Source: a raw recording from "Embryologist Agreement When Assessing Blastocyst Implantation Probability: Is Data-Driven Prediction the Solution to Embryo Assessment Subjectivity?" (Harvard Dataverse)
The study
The deposit holds 143 transmitted-light time-lapse recordings, each of one human IVF embryo in a microwell. Its spreadsheets show that embryologists and a model graded the videos for implantation probability. There are no treatment or control groups.

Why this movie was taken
It is one recording of many, collected as material for grading and not chosen for a particular event, so it may be uneventful. One living embryo lies in a round culture microwell of a time-lapse incubator (EmbryoScope-type, inferred). Grey is label-free transmitted light at one focal plane, so structures outside that plane are blurred or missed; the large ring is the wall of the well. There are 471 frames, about 15 min apart (slightly uneven), from 0.3 h to 117.9 h on the instrument's clock; frame 100 = 25.1 h, 200 = 50.1 h, 300 = 75.1 h, 400 = 100.2 h. Clock zero is not stated (inferred: insemination). Insemination method, culture conditions, pixel size, and this embryo's grade and outcome are not given. No stimulus or treatment is recorded. The movie was made from compressed video, shrunk to 360 px, corner labels blanked, not registered; abrupt whole-field changes of position, focus or brightness are probably from the instrument or dish handling.

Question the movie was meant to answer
How does this embryo's appearance change over the recorded period, when do any changes occur, and what visible features could an observer use to grade it?

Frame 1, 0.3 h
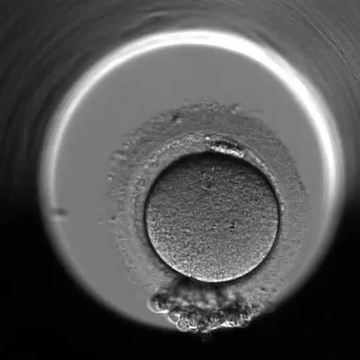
This is a single human egg or newly fertilised zygote, a cell that must run its first days largely on maternal stores. Its cytoplasm holds the mitochondria, proteins and mRNAs. The surrounding zona pellucida, a glycoprotein coat, limits sperm entry and later keeps the blastomeres together. In human embryos generally, sperm entry triggers calcium oscillations that complete meiosis II. A second polar body is released, two pronuclei form and fade, and cleavage follows at roughly one day. The embryonic genome takes over mainly around the 4–8-cell stage, then compaction and blastocyst formation follow by about days 4–6. With no treatment here, the recording tests whether and when this embryo passes those steps, and how evenly and cleanly it divides.

At present it is one undivided cell with a smooth, round cortex and finely granular, fairly even cytoplasm. No pronuclei are visible, as expected if clock zero is insemination, although one focal plane could miss them. A flattened body against the cortex is probably the first polar body, which would mark a mature egg. The broad, grainy surrounding layer is probably zona, perhaps with residual matrix. A clump of rounded cells attached opposite that body is probably leftover cumulus-corona; such limited remnants would fit stripping for ICSI, but fertilisation cannot yet be confirmed.

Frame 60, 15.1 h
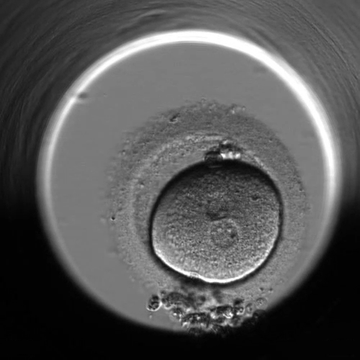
The egg has been activated and is now a pronuclear-stage zygote. Beside the first polar body the cortex rises to a small peak by about 5 h, and a second body sits there distinctly by 10 h, so meiosis II has most likely finished and discarded a maternal chromatid set. This timing supports clock zero being near insemination.

A nuclear envelope has then formed around decondensing chromatin. A faint round area near 8 h becomes a clear pronucleus by 10 h, holding small bodies that are probably nucleolar precursors, and by 15 h it lies closer to the cell centre. In human zygotes, sperm-derived microtubules and dynein draw pronuclei together. A fainter outline pressed against it, across a dark line, is probably the second pronucleus, but normal two-pronuclear fertilisation is not certain in this plane.

The zygote has also shrunk slightly and flattened, widening the perivitelline space near the polar bodies, probably through fluid loss and cortical contraction. The attached cumulus cells have become darker and more fragmented, suggesting they are dying.

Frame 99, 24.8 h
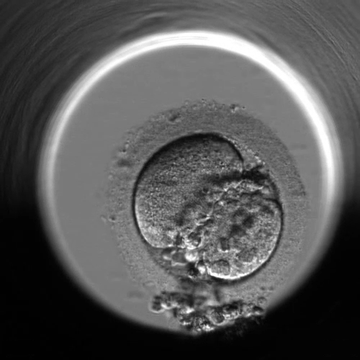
The zygote has completed its pronuclear phase, passed through mitosis and cleaved in two. Through 21.6 h the clear pronucleus stays pressed against its fainter partner, which strengthens the two-pronuclei reading. Its probable nucleolar precursors gather on the side facing that partner, likely as chromatin there becomes polarised before mitosis.

Both outlines are fading at 21.8 h and gone by 22.1 h, and the flattened cell rounds, so CDK1 activation has probably broken down the envelopes and raised cortical tension while the spindle forms. About 2.2 h later, between 24.1 and 24.3 h, a furrow splits the cell, presumably through an actomyosin ring, and the daughters spread into the perivitelline space, partly overlapping.

This cleavage starts cleanly and then becomes untidy. At 24.3 h both prospective blastomeres are large and smooth; a ragged line and a few small bodies appear along the furrow at 24.6 h, and by 24.8 h one cell is lumpy and its border crowded with small rounded bodies, while the other stays smooth. Cortical instability therefore follows furrowing, within about half an hour, and mainly in one daughter. The lumps are probably blebs; whether they are resorbed or persist as anucleate fragments, which would lower its grade, remains open.

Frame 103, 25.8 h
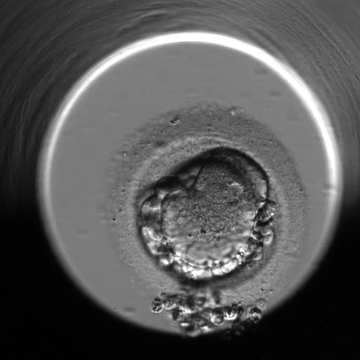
The embryo is finishing a violent first cleavage, and its cortex is shedding or extruding many small membrane-bound bodies as the large cells shift within the zona. At 25.1 h the boundary between the two domains sharpens, but by 25.3 h the lumpy one is crowded with rounded blebs around a smoother granular mass. By 25.8 h that mass has become a large, rounded cell rimmed by blebs, with another cell outline overlapping it as a crescent. The two blastomeres have probably slid or rolled so that one lies partly over the other, though this plane cannot confirm exactly two cells or their relative sizes.

Blebs form where actomyosin pressure pushes membrane off a weakly attached cortex. The lumpiness noted earlier was therefore probably surface blebbing, not abnormal cytoplasm. So far the blebs have been redistributed, with no clear overall resorption; if they pinch off, they take cytoplasm from the blastomeres. A grader would note heavy apparent fragmentation, but should wait for the cortex to settle.

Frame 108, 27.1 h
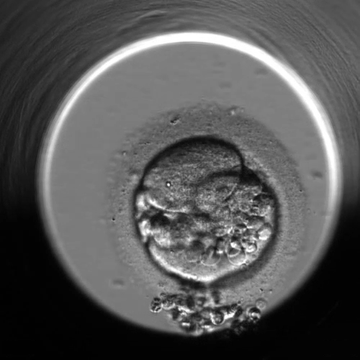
The embryo is still reorganising rather than settling: its large cells roll within the zona, and one smooth blastomere separates from a heavily fragmented remainder. At 26.1 h a sharp cleft divides two large lobes, but by 26.3 h their outlines have changed again, so the furrow seen earlier may not have been a finished division. A small refractile inclusion follows the cytoplasm's movement, swinging along one side of the embryo toward the pole opposite the cumulus. This suggests real cell rotation, probably driven by lingering cortical contractions.

By 26.8–27.1 h the smooth cell is clearly bounded and a cleft deepens beneath it, while a second rounded outline overlaps its flank. Many blebs have become discrete spheres crowded beside the other cell, with some bordering a newly opened fluid space. This favours persistent fragments over resorption, though pinching-off and a lack of nuclei are unproven. Two blastomeres with heavy fragmentation is the likeliest reading, but a hidden third cell from an abnormal cleavage remains possible.

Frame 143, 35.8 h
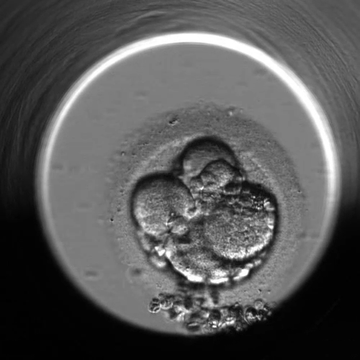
The fragmented half first tries to divide or rearrange, and much later the smooth blastomere completes its second cell cycle. At 27.3–27.6 h a deep cleft cuts into the fragmented half from the cumulus side, and a thin straight border separates a bleb-filled lobe from a smoother granular one, while an elongated granular compartment lies beneath the smooth cell. By 28.1 h the notch has closed over, so this was either a failed furrow or cells sliding over one another. Coming only about 3 h after first cleavage, it strengthens the case for more than two large compartments from an abnormal first division, though some could be anucleate fragments.

The arrangement then changes little through 32.8 h, consistent with interphase, when DNA is replicated. The smooth cell is rounder by 33.8–34.3 h, probably as mitosis stiffens its cortex. It loses its outline at 35.3 h, and by 35.8 h two smaller cells stand apart across a deep cleft in its place. That is about 11 h after first cleavage, near the usual human second cycle, so this cell probably did replicate its DNA first.

The fragmented half's granular cell becomes round and sharply bounded from about 34.8 h, so mitosis may be near, and the broad outline beneath it persists. Small spheres still line the zona, confirming lasting fragmentation. A grader would see three or four uneven large cells, division out of step, and heavy fragments.

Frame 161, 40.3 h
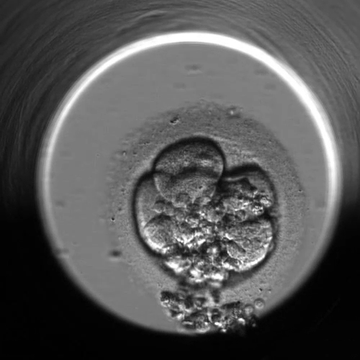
The fragmented half of the embryo has now entered its own division, and its cortex has again become violently unstable. The granular cell stays round until 36.6 h, then by 37.3 h clefts and lobes replace its outline, about 1.5 h after the smooth cell's daughters were clearly separate. Cells then slide over one another, and blebs multiply along this side by 38.1 h.

The broad compartment near the cumulus keeps its rim through 38.8 h, but by 39.6 h small spheres occupy its place beneath a rounded granular mass. It has either divided, broken into blebs or rolled out of focus; its identity remains unresolved. By 40.3 h two lobes flank a notch on the formerly granular side, probably daughter cells, while the two smooth cells persist opposite.

Bleb bursts accompanying both divisions suggest that mitotic contractility is outstripping membrane–cortex attachment. A grader would see at least four large cell-like outlines around a heavily fragmented core, but without visible nuclei the true cell count is uncertain.

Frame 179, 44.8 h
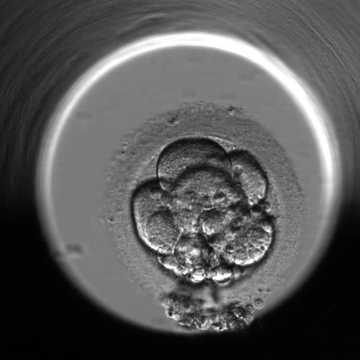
The embryo's fragmented half goes through several more hours of cortical upheaval, then begins to settle, while the two smooth blastomeres opposite hold their shape, as expected in interphase. By 41.1 h a pale, smooth compartment has formed beside the smooth cell farthest from the cumulus, where a bleb-covered lobe had been. That lobe was therefore less settled than the "daughter cell" I suggested. The pale body persists and could be a small blastomere or a large anucleate fragment.

Below it, blebs break up the granular mass through about 43.3 h. By 44.8 h this mass is rounder, a central dome is sharply bounded, and a rounded body is clearer near the cumulus. The cortex has probably relaxed and reattached as mitotic contractility fell, with some blebs retracting or fusing, though cells rolling into focus could also contribute.

Many spheres remain, so resorption is partial at best. A grader would see perhaps five or six unequal cell-like bodies, but without visible nuclei the true cell number stays uncertain.

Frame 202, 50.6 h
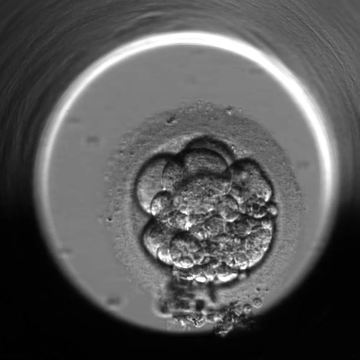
The two smooth sister blastomeres appear to have completed a long interphase and entered their third cleavage almost together, about 14–15 h after their own birth. That is plausible for a human third cycle with DNA replication. Until 47.8 h they largely hold their shape. The sister nearer the cumulus looks rounder and tauter by 48.6 h, probably as its mitotic cortex stiffens, and by 49.6 h a notch separates a pale, smooth lobe from a lumpier, granular one. By 50.6 h the cleft is deep, and the other sister's single dome has become overlapping smaller outlines, probably two daughters.

Small spheres crowd the new cleft, so even the smoother lineage probably blebs as it divides. The "pale" compartment has turned granular and lumpy since about 47 h, which weakens the idea of a simple clear fragment, though overlapping blebs could explain it.

The fragmented half shows no clear division. A grader would see continuing but uneven cleavage, heavy fragmentation and no reliable cell count.

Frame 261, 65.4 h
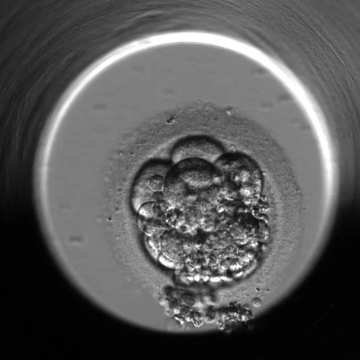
The embryo spends most of this interval in a long quiet phase after the third cleavage. From about 53 to 63 h, four large domes away from the cumulus keep their places and boundaries, supporting completed divisions among the smooth cells, though one dome may be the formerly pale compartment. The embryonic genome normally takes over around now, but these frames cannot show that.

The fragmented half does not recover. By 53–56 h, many of its discrete spheres have given way to a coarser, finely lumpy mass, which remains. Fragments are probably shrivelling or breaking up, perhaps around a degenerating or arrested blastomere; persistent surface blebbing is an alternative.

By 65.4 h a flank dome next to that mass has bulged and turned lumpy, and small spheres cluster at its edge, so renewed cortical contraction, possibly mitosis, may be starting; no furrow is clear. Small round outlines over neighbouring domes since about 58 h could be fragments or vacuoles. Deep clefts show no compaction yet. A grader would see patchy development with severe fragmentation.

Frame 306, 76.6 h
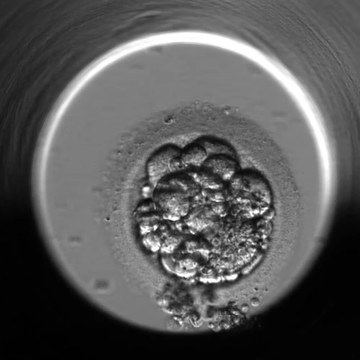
The smoother cells have entered another cleavage wave after a pause of nearly a day. The flank dome beside the fragmented mass rounds by 67.4 h but stays a single outline, so its earlier bulging was probably cortical contraction without clear division. The other large domes hold their places through 71.1 h.

The cell on the opposite flank then divides: it is indented at 71.6 h, and by 71.9–72.4 h two rounded cells stand apart in its place. By 72.9 h they have shifted, and one is no longer seen as a separate dome, probably because it has rolled or sunk among its neighbours. At 74.6–76.6 h smaller rounded outlines replace the domes farthest from the cumulus. Several cells have therefore probably divided within about five hours, out of step; some small bodies may be new blebs.

In other human embryos, transcription block usually arrests cleavage around the 4–8-cell stage, so these divisions hint that genome activation succeeded in this lineage.

Near the cumulus, a smooth granular compartment, clear by 70.9 h, is replaced by two rounded granular lobes by 73.4–74.1 h, so it has probably divided too, although blebbing could look similar. That would make it a living blastomere beside the inert mass. The adjoining lumpy mass stays inert, probably degenerating or arrested. Sharp clefts show no compaction, so a grader would see more cells, uneven and heavily fragmented.

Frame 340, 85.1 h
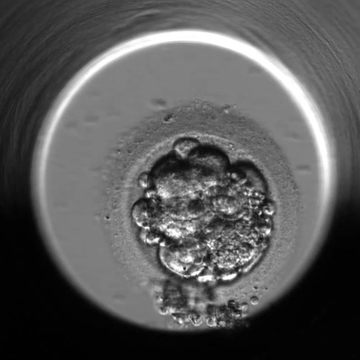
The smoother lineage is probably beginning to compact, while the fragmented half is left out. Through 80.9 h its cells still shift and show separate outlines, with small bodies crowding the zona away from the cumulus, so further division cannot be excluded. By 83.6 h central cells meet along flat, Y-shaped contacts; by 85.1 h many of those boundaries have faded and the mass has drawn away from the zona, leaving one small rounded body outside it. Blurring by focus could add to this, but would not easily explain the retraction.

In human embryos, compaction depends on actomyosin contraction at free cell surfaces, with E-cadherin holding the contacts together. Here the same cortical machinery that caused blebbing may now be pulling cells together.

The inert lumpy mass, the smooth compartment near the cumulus and peripheral spheres stay outside, perhaps because damaged cells and fragments cannot adhere or contract. A grader would see early, partial compaction with substantial exclusion; whether it holds remains open.

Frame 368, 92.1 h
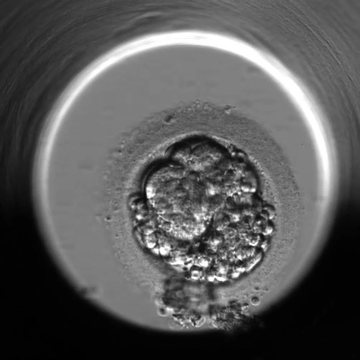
The smoother lineage loosens, then compacts far more convincingly. By 86.4–87.4 h rounded cells stand out again across deep clefts, and by 88.6–89.9 h smaller domes crowd the end away from the cumulus, so some cells have probably divided. The compaction I suggested at 85.1 h was therefore transient at best; mitotic cells commonly round up and loosen their contacts.

From 90.9 h the central cells flatten together, and by 92.1 h they form one broad, smooth-edged mass with faint internal boundaries. Cortical tension at free surfaces, with cadherin-held contacts, is probably drawing them into a morula. A few outlines persist at the far end, so compaction is still incomplete.

The smooth compartment near the cumulus keeps its dome through 90.9 h, but by 92.1 h small spheres occupy its place. It may have fragmented, though rolling out of focus or joining the morula is possible. The lumpy mass and spheres remain excluded. A grader would see a reduced, partly compacted morula around day 4, whose ability to cavitate is untested.

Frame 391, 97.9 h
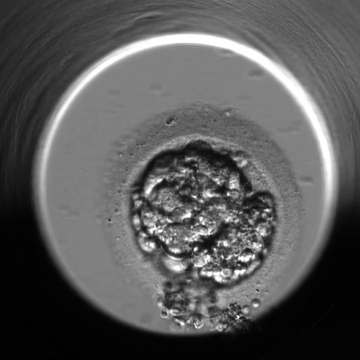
The smoother lineage completes a more unified compaction and may be making its first attempts at cavitation. By 94.1 h a smooth dome near the cumulus has reappeared and lies against the mass, and by 94.9 h it shares its contour. This makes fragmentation of that compartment, which I raised at 92.1 h, less likely. One cell at the far end stands out as a dome at 94.1 h, then flattens into the mass by 95.9 h, as adhesion and cortical tension would predict.

A sharply rounded structure appears within the mass at 94.9–95.9 h and is replaced by a curved, crescent-like outline at 96.9 h. It could be a fluid pocket, formed as outer cells seal with tight junctions and pump sodium inward, drawing in water. A vacuole or engulfed fragment is equally possible. By 97.9 h irregular internal outlines show no stable cavity, though a focus change may contribute.

The lumpy mass remains excluded. A grader would see a compacted morula of reduced size, not yet a blastocyst.

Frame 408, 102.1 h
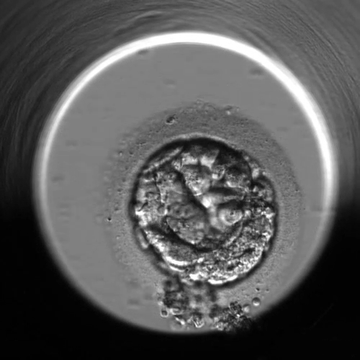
The compacted lineage has begun sustained cavitation and is becoming an early blastocyst. Until 99.4 h it is still a crowded mass, but at 99.9 h narrow clefts run between its cells. By 100.6 h the cells nearest the zona are flatter and more polygonal. A smooth curved boundary inside the embryo is distinct by 101.4 h and persists at 102.1 h, unlike the transient outlines seen earlier.

Outer cells are probably acting as a sealed trophectoderm: Na⁺/K⁺-ATPase drives ions inward, water follows, and small pockets between cells merge as pressure stretches the epithelium. The embryo's enlargement supports this. It fills much of the space beneath the zona and presses the excluded lumpy mass into a crescent against it, which suggests that this mass is compressible and outside the epithelium.

Rounded cells still project into or overlie the cavity, so no inner cell mass can be identified. The zona has not obviously thinned. A grader would see blastulation starting around 100–101 h, with much excluded material.

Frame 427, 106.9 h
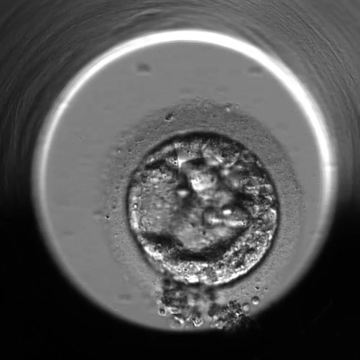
The early blastocyst inflates, abruptly contracts and re-inflates, showing that its outer cells can repeatedly build up fluid pressure. From 102.1 to 103.9 h the cavity widens by about 6% in overall diameter, its lining smooths and flattens, and the lumpy mass is squeezed into a thinner crescent. Then, within one 15-minute step, by 104.1 h, rounded cells crowd the cavity space, the embryo's edge turns bumpy and its outline narrows by about 5–7%. Pumping and slow leakage could not empty it so fast; fluid has probably escaped through briefly opened junctions, perhaps as a cell divided or the epithelium contracted. Focus alone would not explain the relaxed outer edge.

The change is roughly a fifth of the volume or less, so it falls short of the more than 50% loss that one clinical study required before calling a collapse (PMC6993169).

Recovery is slow by comparison. The clear cavity is back by 105.1–105.4 h, the former width is regained only after about 2.5 h, and by 106.9 h the embryo is larger and rounder than before, its margin pressed smoothly against a slightly thinner zona. The leak has therefore resealed, and ion-driven water uptake has presumably continued.

A cluster of cells opposite the clear cavity could include the inner cell mass, but overlying cells prevent identification. A grader would see an expanding blastocyst with one recovered contraction and persistent excluded material.

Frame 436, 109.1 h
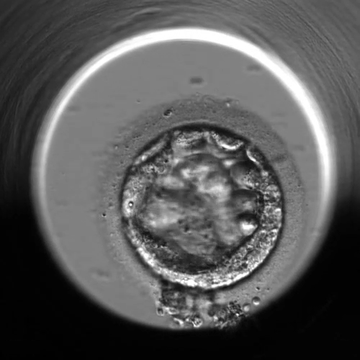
The blastocyst has gone through a sustained expansion with no sign of another collapse, so its epithelium is probably pumping in fluid faster than it leaks out. Over about two hours its diameter grows by roughly 7%, close to a quarter more volume if it is spherical. The zona's inner edge is pushed outward while its outer edge barely moves, so the coat is now clearly thinning.

Pressure is also reshaping the cells. Those away from the cumulus flatten into a scalloped row against the zona, and by 107.9 h broad, straight-edged outlines span the embryo, probably stretched trophectoderm seen face-on. Their size suggests that few cells are sharing this load, as expected after so much material was excluded. The lumpy mass is compressed into a still thinner crescent.

Rounded bodies that projected into the cavity are drawn back to the flank beside that mass by 108.9 h, as if attached to the wall; they could be inner cells or fragments. The cluster I considered as inner cell mass has spread out, weakening that candidate. A grader would see good expansion, sparse trophectoderm and no convincing inner cell mass.

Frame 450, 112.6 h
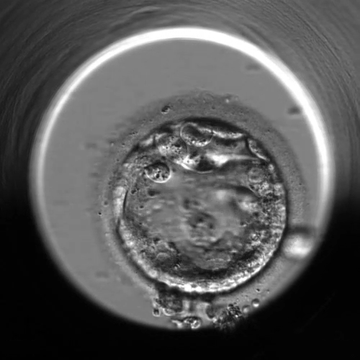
The blastocyst keeps expanding, with one brief pause. It grows quickly to about 111.1 h, stalls or shrinks by about 1% until roughly 112 h, then resumes; overall it widens by about 9% in 3.5 h, close to a third more volume if spherical. Ion-driven fluid uptake therefore still outpaces leakage, and the zona stretches further.

The pause coincides with unrest in the wall, so rounding cells may have loosened junctions for a while. Near the pole away from the cumulus, a rounded cell stands out by 111.4 h, and at 111.9 h a flank cell briefly rounds up into the cavity and is gone at 112.1 h. Nearby, a straight-edged, polygonal cell at 112.1 h gives way to a taut sphere with granules by 112.6 h. Stretched epithelial cells round up this way in mitosis, when their cortex stiffens, but no furrow is visible and dying cells can also round. Two spheres that come into view over the cavity at 110.6–110.9 h could be dividing cells, inner cells or fragments.

A small cap appears over the zona, flush with the embryo's edge beside the excluded mass, in a single step at 109.9 h, just as that mass begins to shift, and then grows outward. It may be cells or fragments herniating through a gap in the zona, though it is out of focus and debris is possible. A grader would still find no compact inner cell mass.

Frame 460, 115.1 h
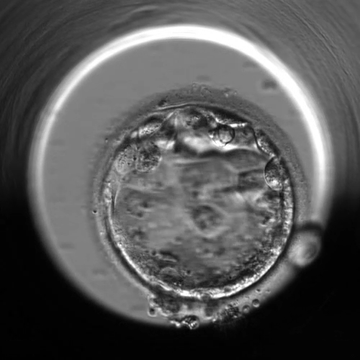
The blastocyst expands steadily, without another pause, so fluid uptake still outruns leakage. It widens by about 8–9% over 2.5 h, roughly a quarter to a third more volume if spherical, and slightly faster in the second half, which could mean more uptake or a more yielding zona. The zona thins further and the excluded crescent is pressed tighter against it.

The granular sphere near the pole away from the cumulus becomes irregular by 113.1 h, and two rounded granular bodies lie side by side there by 114.6–115.1 h. It has probably divided, although a neighbour entering focus could look similar.

On the opposite flank, a sphere over the cavity at 113.6 h becomes a teardrop-shaped cell with a fine tail at 113.9 h, then rounded bodies lie against the wall. It may have been tethered by a cytoplasmic strand and pulled back.

The body over the zona now has a spherical outline and reaches beyond the coat, favouring a herniated cell or fragment over debris. A grader would see strong expansion, sparse trophectoderm and no compact inner cell mass.

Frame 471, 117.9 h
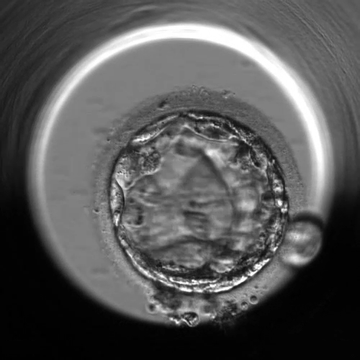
The blastocyst makes a last expansion and then abruptly deflates in part. It widens by about 4% until 116.9 h, narrows by roughly 7% within a single 15-minute step, by 117.1 h, and is about a tenth narrower than its peak by 117.9 h, a loss of around a quarter of its volume. As in the earlier contraction, the speed points to fluid escaping rather than pumping slowing down. The wall on the side of the body over the zona is the first to buckle at 117.1 h, then wall cells thicken and scallop all round while the zona rebounds elastically. Junctions probably opened as the sparse epithelium contracted or its cells divided; the cavity remains, so collapse is incomplete.

The paired granular bodies persist, and one stretches into an angular cell by 116.4 h. This supports the division I suggested, with a daughter respreading into the wall. A refractile sphere nearby repeatedly turns jagged and round, then disappears from view by 117.9 h; it could be a blebbing cell or fragment.

The body over the zona rounds and enlarges at the same step as the deflation, suggesting outflow through a gap, though focus may contribute. If it is trophectoderm, graders would count it as the start of hatching, which they define as trophectoderm herniating through the zona (PMC9355433); a fragment would not count. A grader would see a partly deflated blastocyst after late expansion, with sparse trophectoderm, excluded material and no compact inner cell mass; re-expansion remains untested.

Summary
This embryo cleaves on its maternal stores, then relies on cell adhesion and epithelial fluid pumping to form a blastocyst. A probable second polar body appeared by about 9–10 h. One clear pronucleus, with a fainter probable partner, persisted until 21.6 h and was gone by 22.1 h.

First cleavage, at 24.3 h, began with a clean furrow; violent blebbing followed within half an hour, mainly in one daughter, probably because actomyosin contraction overwhelmed membrane–cortex attachment. The smooth half divided at 35.3–35.8 h and again around 50 h, with another probable wave at 72–77 h. The other half opened and closed a deep cleft at 27.3–28.1 h, blebbed again at 37–43 h and left a lumpy, inert mass.

Compaction was tentative at 85.1 h, loosened, then resumed from 90.9 h, leaving that mass outside. Sustained cavitation began around 100–101 h, presumably through ion-driven water uptake by the trophectoderm. The blastocyst contracted abruptly at 104.1 h, regained its width by about 106.6 h, expanded with a short pause near 111–112 h until 116.9 h while thinning the zona, and partly deflated, again abruptly, from 117.1 h.

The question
The movie answers this partly. The order and timing of the visible changes are clear: pronuclear fading (21.8–22.1 h), first cleavage (24.3 h), smooth-lineage divisions (35.8 h, 50 h and 72 h), firm compaction (90.9–97.9 h), cavitation (99.9–102.1 h) and expansion (105.1–116.9 h). An observer could grade the heavy fragmentation, uneven and asynchronous division, partial compaction with exclusion, two sudden contractions, zona thinning, sparse trophectoderm and lack of a compact inner cell mass (117.9 h). Both contractions are well short of the more than 50% volume loss used in one study to define collapse (PMC6993169). Cell counts, normal two-pronuclear fertilisation and inner cell mass presence remain uncertain in one plane without visible nuclei. The frames cannot show implantation potential.

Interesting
1. The smoother lineage probably built most of the blastocyst while much of the fragmented half was excluded. In other human embryos, cells left outside blastocysts often lacked many chromosomes, in patterns expected from tripolar mitosis (PMC5575028), and fragments can carry whole chromosomes (PMC10875028). Exclusion here is fairly certain; whether it removed aneuploid cells or only reflects failed adhesion is a guess. Separate sequencing of the excluded mass and trophectoderm would test it.

2. Bleb bursts accompanied several divisions, and the first came just after a clean furrow. Another embryo of the same set also blebbed at its first cleavage but had two smooth cells about 4 h later, so it is the persistence here that stands out. A third large compartment may have arisen then too. Weak cortical anchoring or an abnormal spindle could explain this. The link with division is moderately sure, the mechanism unproven. Live imaging of chromatin, spindle, actin and ezrin in donated research embryos would distinguish them.

3. A body over the zona, beside the excluded material, appeared suddenly at 109.9 h and grew larger and rounder at the same step as the final deflation. It could be a herniated cell or fragment forced through a gap, perhaps an ICSI puncture, and might be the start of hatching. Confidence is low to moderate. Focal stacks with membrane and nuclear dyes would show any gap, continuity and nucleus.

